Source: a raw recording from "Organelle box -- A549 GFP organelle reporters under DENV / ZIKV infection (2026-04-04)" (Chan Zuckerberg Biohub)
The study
Live human A549 lung adenocarcinoma cells, each well carrying one GFP-tagged organelle marker, were imaged in 3D on a spinning-disk confocal under three conditions: uninfected, dengue-infected and Zika-infected. For this marker there is one well per condition.

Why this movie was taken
It is one of nine fields from the dengue well (A5), part of a collection comparing organelle markers across conditions; it was not chosen for what it shows. Left panel: GFP-tagged PNPLA2, a marker for lipid droplets, as a maximum projection that may not span the full cell depth (gamma 0.7, fixed contrast, reduced in size; the brightest parts can saturate). Right panel: label-free phase of the same field, one plane. Scale 0.352 µm per pixel. Only five frames, at 0, 6, 12, 18 and 24 h after the first; filming began a few hours after virus was added, dose not given. No channel reports which cells are infected. Cells can move, divide or detach unseen between frames. Bleaching, drift and focus are uncorrected. Fields of one well may overlap and are not independent replicates.

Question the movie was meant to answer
Do the PNPLA2 signal, or the cells' number, shape and appearance in phase, change over 24 h in the dengue-treated well, and does any change differ from the uninfected and Zika wells?

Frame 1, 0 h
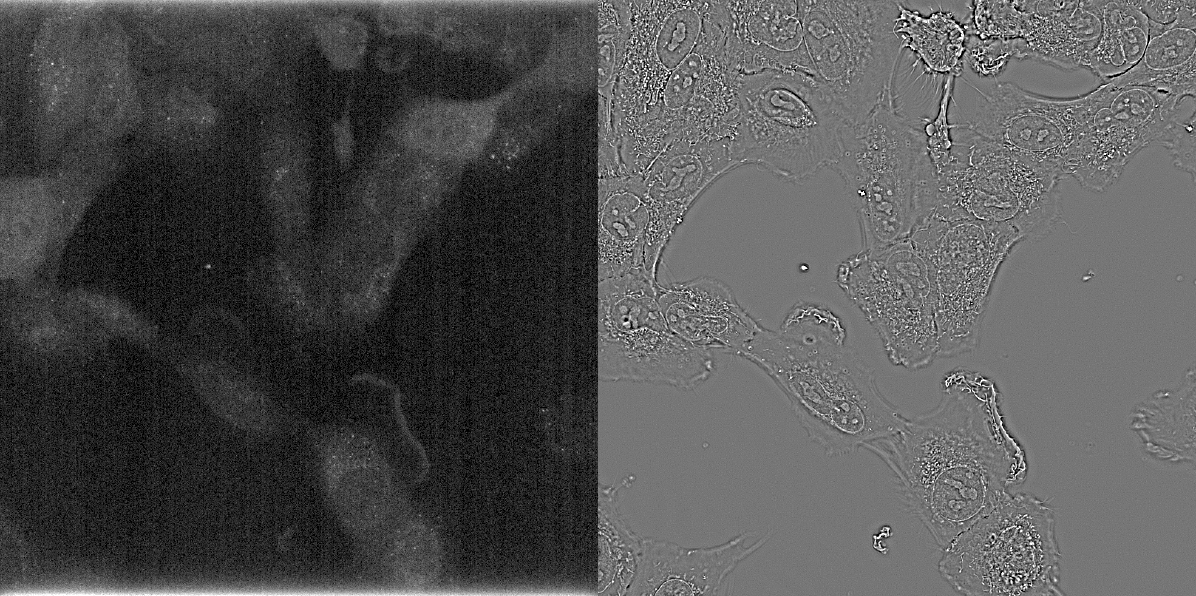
These A549 cells, a lung epithelial cancer line, carry GFP on PNPLA2 (ATGL), the lipase that takes the first fatty acid off stored triglyceride. It is known to move between cytosol, ER and lipid droplet surfaces, where ABHD5 activates it and G0S2 or HILPDA restrain it, so GFP here reports where the enzyme is, not how much lipid is stored or how fast it is broken down. Dengue replicates on remodelled ER; in other work its capsid protein binds droplets [PMC2760139] and infection can drive lipophagy, which burns droplet fat for energy [PMC3185800]. The experiment asks whether enzyme placement or cell health shifts over a day.

At this first point, a few hours after virus was added, most PNPLA2 appears diffuse and dim, varying between cells. Over it lie scattered puncta, about 55 in the field and densest in one upper-left cell and one at the upper-right island edge, probably enzyme-coated droplets. The many granules in phase could be droplets, but also lysosomes, mitochondria or other vesicles. Most cells look healthy: flat, with smooth oval nuclei and clear nucleoli, joined in loose islands around open substrate. Several raise thick ruffled edges, and three of these also show as curved GFP bands, probably cytosolic enzyme in a thicker fold. One contracted, spiky cell near the upper island may be stressed, detaching or pulling in its tail. Nothing here identifies an infected cell.

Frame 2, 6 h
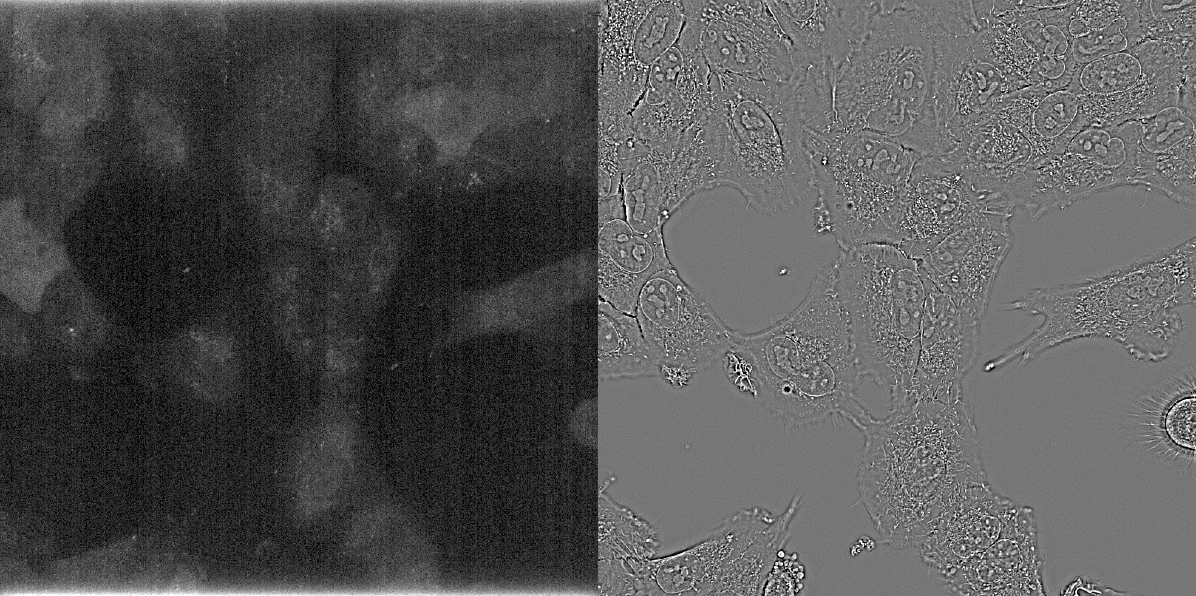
The A549 cells spend these six hours migrating and re-spreading, with no sign of collective damage. Flat cells with clear nucleoli now occupy the upper gap where the spiky cell stood; it may have re-spread or left unseen, so my suggestion of stress is unproven. An elongated cell with a narrow tail now lies on the open substrate to the right. Below it, where only a thin, flat cell margin was seen before, a smooth rounded cell holds on by radiating fibres, probably retraction fibres of mitotic rounding, though early detachment can look similar. One cell at the bottom edge of the field is different: shrunken and covered in round blebs, it is probably dying by apoptosis, which ordinary culture turnover can also produce.

PNPLA2 stays mostly diffuse. A few puncta clusters persist or appear, one still near the upper-right island's edge and others in central cells, but the field now holds fewer puncta, about 37 against 55, even though the cells cover more ground. So the lipase is not gathering on droplets; some droplets may have been used up or lost their enzyme coat, or lie outside the imaged depth. The large ruffled margin and its GFP band have gone, which fits a temporary fold of cytoplasm.

In other work dengue needs about a day to complete a cycle, so healthy-looking cells here do not rule out infection.

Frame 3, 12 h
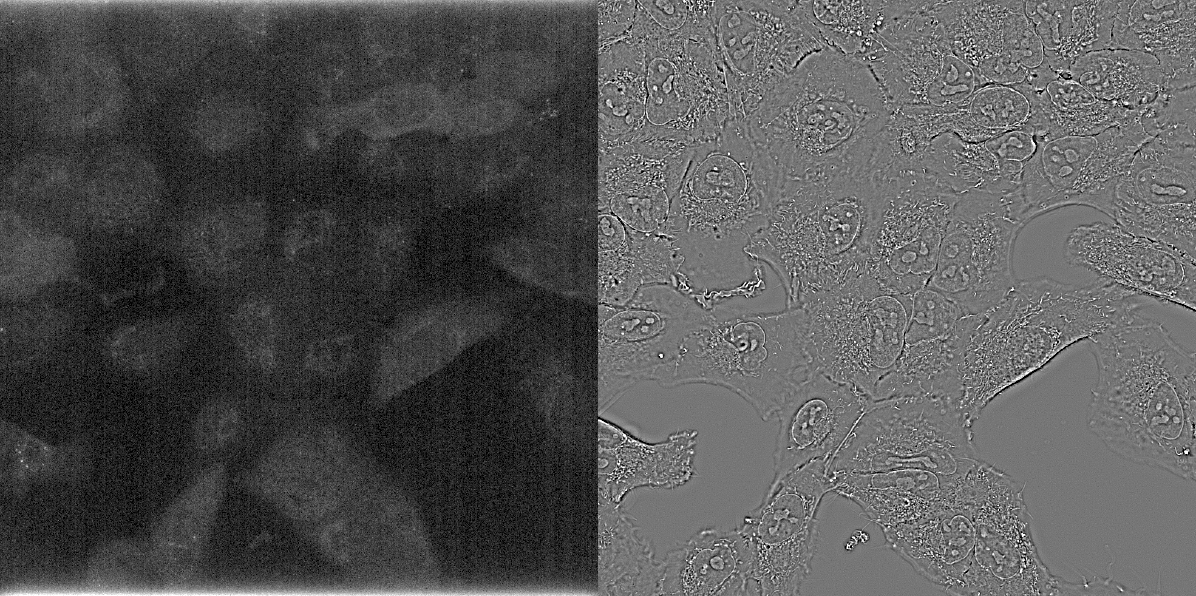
The A549 cells are closing the open substrate by spreading and migrating, and cover of the field rises from roughly 73% to 87%. The upper bay between islands is now largely covered by flat cells, and more nuclei lie in the centre, though six-hour gaps cannot separate division from cells moving in. The rounded cell is gone, and a broad, flat cell lies on the same spot. This fits mitotic exit and re-spreading, but I cannot link the two or see a division. The blebbing cell at the bottom edge is gone too. Nuclei stay mostly smooth and oval with clear nucleoli, so there is no visible widespread virus-induced damage.

PNPLA2 remains mostly diffuse and looks slightly dimmer in several central cells. Thinner spreading, bleaching or focus could explain that without enzyme loss. Several cells hold faint crescents beside or around the nucleus, probably enzyme in the thicker perinuclear cytoplasm, on ER or on small droplets. A ruffled margin bordering the remaining bay again coincides with a faint GFP band, supporting the earlier idea of folded cytoplasm. Puncta thin out further, to about 28, and are now concentrated in a few cells, most clearly one entering the lower-left bay and one at the upper right. Nothing suggests a general move of lipase onto droplets; most cells are losing visible puncta.

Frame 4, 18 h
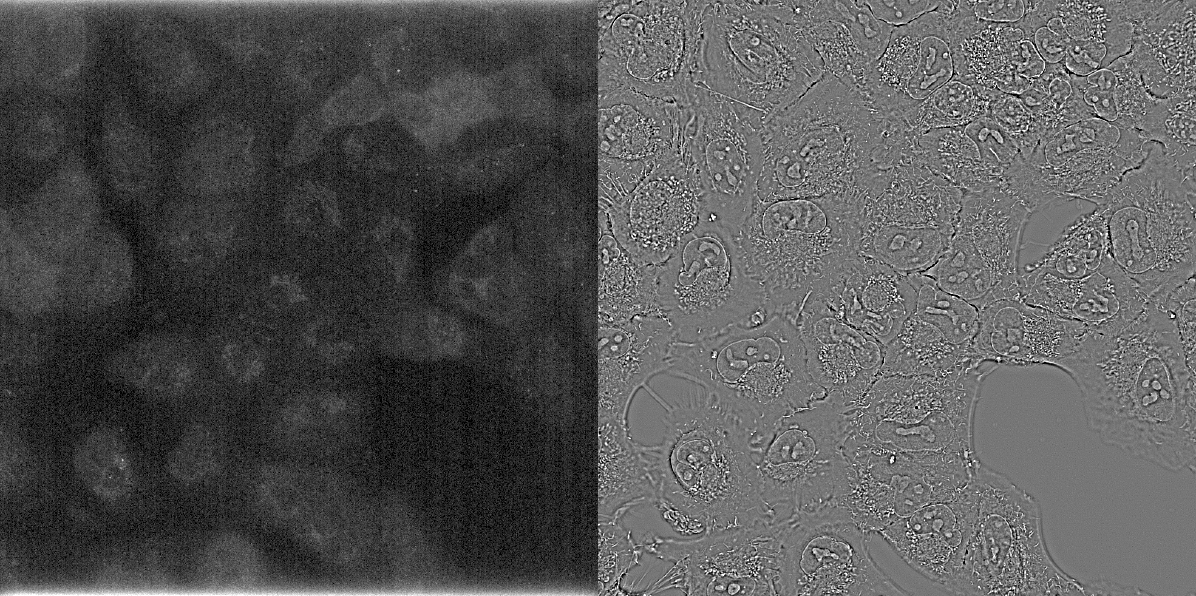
Many A549 nuclei are now dented into kidney or horseshoe shapes, each wrapped around a rounded mass of granular cytoplasm. By eye about 15 of 40 nuclei are notched this way, against 2 of 38 six hours ago, and 9 of 84 in two uninfected fields at this time. In other work flaviviruses, dengue included, gather ER into a large perinuclear replication compartment [PMC10754076], which is a good candidate for the mass; crowding and the naturally lobed nuclei of A549 may add to it. Without a viral marker I cannot call any one cell infected. The cells keep closing the open substrate, covering about 92%, including most of the lower-left bay. Nucleoli stay clear and no wave of death is seen.

PNPLA2 stays mainly diffuse but gathers into clearer perinuclear patches and short ribbons, and these lie in and around the granular masses, several of them inside the nuclear notches. This may be enzyme on concentrated ER, where ATGL can reside before reaching droplets [PMC3138737], on Golgi-associated membrane, or on clustered droplets; thicker cytoplasm would also brighten it. A newly spread lower-left cell, itself with a notched nucleus, holds a few bright puncta, probably coated droplets. Elsewhere puncta are down to about 19. One upper-left cell is packed with phase granules yet has mostly diffuse GFP, so those granules are either not droplets or carry little concentrated lipase.

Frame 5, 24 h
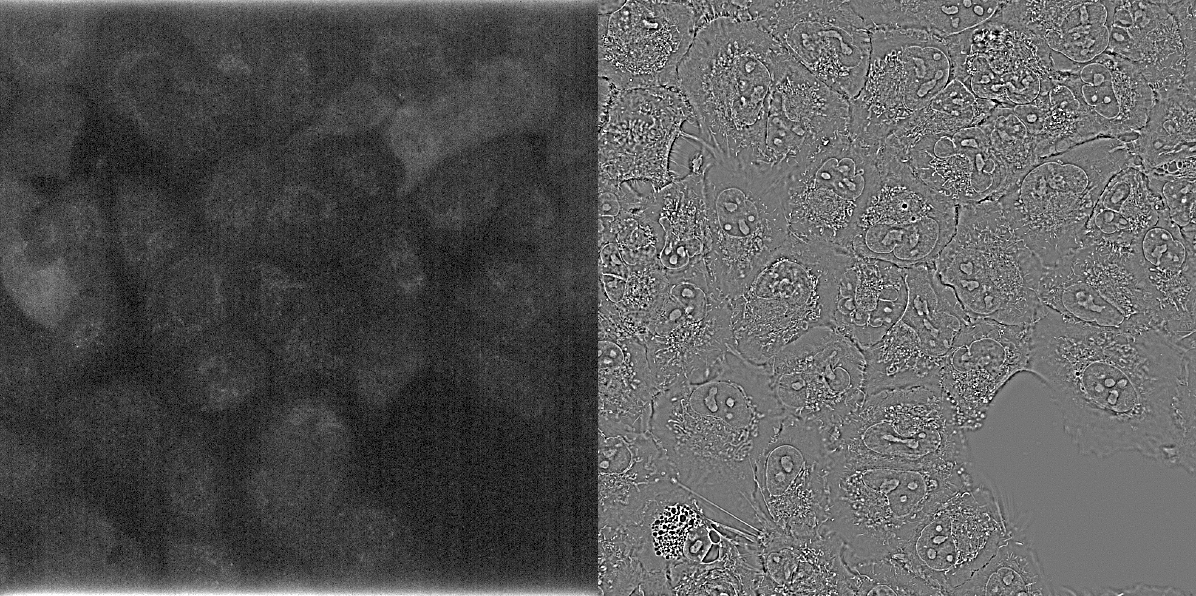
The A549 cells have nearly closed the lower-left gaps while the lower-right bay stays open, so total cover barely changes and the sheet is mainly crowding. Indented nuclei persist, about 15 of 47 by eye against 13 of 88 in two uninfected fields at this time, still folded around granular perinuclear masses. Nucleoli remain clear. A few cells now show coarse vacuoles: a compact body in the former lower-left gap, a row of clear vesicles at the upper-right edge, and a granular cell in the upper island. The lower-left body is packed with vesicles whose contents look less dense than cytoplasm, beside a compartment holding a nucleolus-like body, so it is probably a heavily vacuolated cell, alive or dying. It has no GFP accumulation, which argues against lipase-rich droplets. Dengue could cause this, but so can ordinary stress.

PNPLA2 still shows no general move onto droplets. Bright puncta are now down to about 9, although the cells remain in focus in phase. Droplets may have been consumed, as dengue-driven lipophagy does in other work [PMC3185800], or the enzyme may have left them; GFP alone cannot say which, and a shift in the imaged depth is possible. Thin perinuclear ribbons persist around the granular masses, probably enzyme on ER, Golgi-associated membrane or grouped droplets. One left-edge cell is brighter but diffuse, which fits thicker cytoplasm or higher expression better than droplet recruitment.

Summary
PNPLA2 (ATGL) starts triglyceride breakdown and is known to move between cytosol, ER and lipid droplets, so its GFP reports enzyme location, not fat content or lipolysis. At 0 h the A549 cells form loose islands, with mostly diffuse enzyme and about 55 scattered puncta, probably coated droplets. By 6 h cells have migrated and re-spread; one rounded cell holds on by radiating fibres, possibly in mitosis, and one at the edge blebs as if dying. Cover of the field rises from about 63% to 92% by 18 h, then stalls with the lower-right bay open. Ruffled edges with matching GFP bands at 0 and 12 h are probably folded cytoplasm. From 18 h many nuclei are dented into kidney or horseshoe shapes around granular perinuclear masses (about a third, against under a tenth up to 12 h), and PNPLA2 patches and ribbons lie on those masses. Meanwhile puncta fall steadily, to about 9 at 24 h. At 24 h a few cells are coarsely vacuolated, the clearest a vesicle-packed body at lower left.

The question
The movie answers this partly. The cells spread, crowd and gain visible nuclei, though division and inward migration cannot be separated, and there is no widespread death. Two changes go beyond crowding. Notched nuclei rise from 6 of 92 (0 to 12 h) to 30 of 87 (18 and 24 h); two uninfected fields, equally crowded or nearly so, had 22 of 172 at those late times. PNPLA2 puncta fall about sixfold from 0 to 24 h; another dengue field fell from 88 to 38, while two uninfected fields held steady (49 to 52 and 37 to 42). Two Zika fields were mixed (54 to 34, and 62 to 62), so dengue and Zika are not cleanly separated. Perinuclear PNPLA2 patches also occur in uninfected cells and are not a dengue signature. With one well per condition, few fields, nuclei scored by eye and no infection marker, these differences are suggestive, not proof.

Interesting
1. Notched nuclei around granular masses with PNPLA2 ribbons (18 and 24 h). Dengue gathers ER into perinuclear replication compartments in other work [PMC10754076], which could push in the nucleus and bring ER-bound lipase with it; crowding may contribute. I am fairly sure of the pattern, unsure of its cause. Co-label ER, Golgi and dengue NS3 or dsRNA, in infected and density-matched uninfected cells.

2. Disappearing PNPLA2 puncta (0 to 24 h). Droplets may be consumed by lipophagy, as dengue does in other cells [PMC3185800], or the lipase may leave them; granule-rich cells with diffuse GFP (upper left, 18 h) show that granules alone do not mark coated droplets. The loss is clear in this field, its link to infection moderate. Add a neutral-lipid dye and LysoTracker, block autophagy, and image the full cell depth.

3. Vacuolated cells (24 h). Honeycombs of clear vacuoles also appear at 24 h in the dengue and Zika fields I compared, but not in the two uninfected ones. It could be virus-induced vacuolation, dying cells or chance in few fields. I am confident of the structure, not its origin. Image every few minutes with ER, caspase and membrane-integrity markers, then stain for viral antigen.

